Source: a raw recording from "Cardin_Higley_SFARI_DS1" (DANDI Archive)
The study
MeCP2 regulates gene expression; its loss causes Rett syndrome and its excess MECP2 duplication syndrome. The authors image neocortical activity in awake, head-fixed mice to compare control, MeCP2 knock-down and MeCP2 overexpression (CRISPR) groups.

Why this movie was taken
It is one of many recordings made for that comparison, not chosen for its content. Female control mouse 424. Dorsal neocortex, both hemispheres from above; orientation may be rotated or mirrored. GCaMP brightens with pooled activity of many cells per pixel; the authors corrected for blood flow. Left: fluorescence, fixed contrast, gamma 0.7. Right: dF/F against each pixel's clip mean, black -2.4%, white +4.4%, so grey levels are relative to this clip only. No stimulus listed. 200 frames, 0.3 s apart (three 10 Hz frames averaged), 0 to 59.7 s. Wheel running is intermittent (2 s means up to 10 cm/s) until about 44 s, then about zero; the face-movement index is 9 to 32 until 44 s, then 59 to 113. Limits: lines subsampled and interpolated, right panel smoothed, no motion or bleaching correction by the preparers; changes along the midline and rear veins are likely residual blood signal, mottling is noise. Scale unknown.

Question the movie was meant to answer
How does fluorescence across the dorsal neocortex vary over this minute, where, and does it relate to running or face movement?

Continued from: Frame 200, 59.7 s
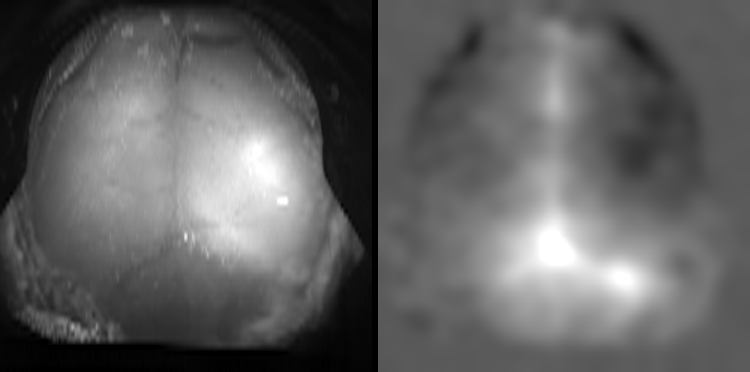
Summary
Thalamic input, long-range connections and neuromodulators can make cortical neurons fire together, and calcium entry then brightens GCaMP. Until 44 s this control cortex followed the animal's running. Broad or sensorimotor-weighted high states came with each bout (0–6, 13.2, 15.9–18.0, 24.0, 31–38 and 41.4–44 s), starting at or just before it, and shared low states filled the pauses (7–11, 21, 26–30 and 40 s). Matching regions usually changed together, with larger swings in the hemisphere with brighter resting fluorescence, probably partly because of expression or optical access.

The largest changes followed the probable venous confluence, midline and rear border, low at 21.6 and 40.2 s but high at 42.0, 45.0 and 59.7 s. Residual blood signal therefore probably inflated several sheet-wide swings, including the strong one at 45.0 s. The cortical surface moved sideways far too little to explain them. Once running stopped, the 45 s state collapsed, and sensorimotor cortex returned to about its earlier resting level despite strong face movement. Area names and neural causes remain inferred.

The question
The movie answers most of this. Fluorescence varies broadly across both hemispheres (13.2, 35.7, 43.2 and 45.0 s), focally in paired probable sensorimotor areas (13.8, 24.0 and 47.4 s), and most strongly along the probable sinuses.

Before 44 s it tracks running. In two-second averages, sensorimotor cortex sits at about +0.7% and +1.0% on the two sides when speed is at least 3 cm/s, and −0.5% and −0.6% otherwise; its correlation with speed is about 0.7, and frontal cortex reaches 0.85 to 0.87. No shifted alignment of the speed record does as well. The same mouse in a later segment and a second control also brighten with running; a third control, which did not run, brightens with face movement. Face movement fits about as well here (0.77 to 0.83 in sensorimotor cortex), but it rises and falls with running, so the two cannot be separated. After 46 s they part: face movement is high, running is zero, and cortex away from the sinuses is mostly at or below average, which favours a running-linked state over face movement alone.

Two limits remain. The confluence also brightens with running (0.6), and locomotion raises fluorescence even in GFP mice (PMC12119086), although the sensorimotor correlation remains about 0.5 after allowing for the confluence. Two-second averages cannot order wheel and cortex. Control animals alone say nothing about MeCP2.

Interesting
1. Probable sensorimotor cortex rises while frontal cortex is slightly below average at 23.7–24.9 s, and again at 30.9 s and around 33–35.4 s, though frontal cortex rises too at 13.2 and 45.0 s. Drive may shift between networks within a run rather than lift the whole sheet. The pattern is clear; its neuronal origin is moderately likely. Atlas registration and wheel speed at frame resolution would show whether it marks a phase of running.

2. Paired lateral sensorimotor cortex dips during stillness with strong face movement (47.4 and 54.6–55.5 s) while the venous confluence stays above average. This could be withdrawn drive, active inhibition, or a different behaviour such as grooming. The dips are clear; their cause is open. Face video, haemodynamic-control imaging and interneuron recordings would test it.

3. The venous confluence is mostly low in pauses before 44 s (about −2%) but high during the later stillness (about +2.7%), with dark frontolateral margins. The same stillness thus goes with opposite sinus signals, so posture, straining or venous pressure may set sinus blood separately from running. A non-neural origin is fairly likely. Calcium-insensitive GFP mice, with breathing and heart-rate recordings, could test this.

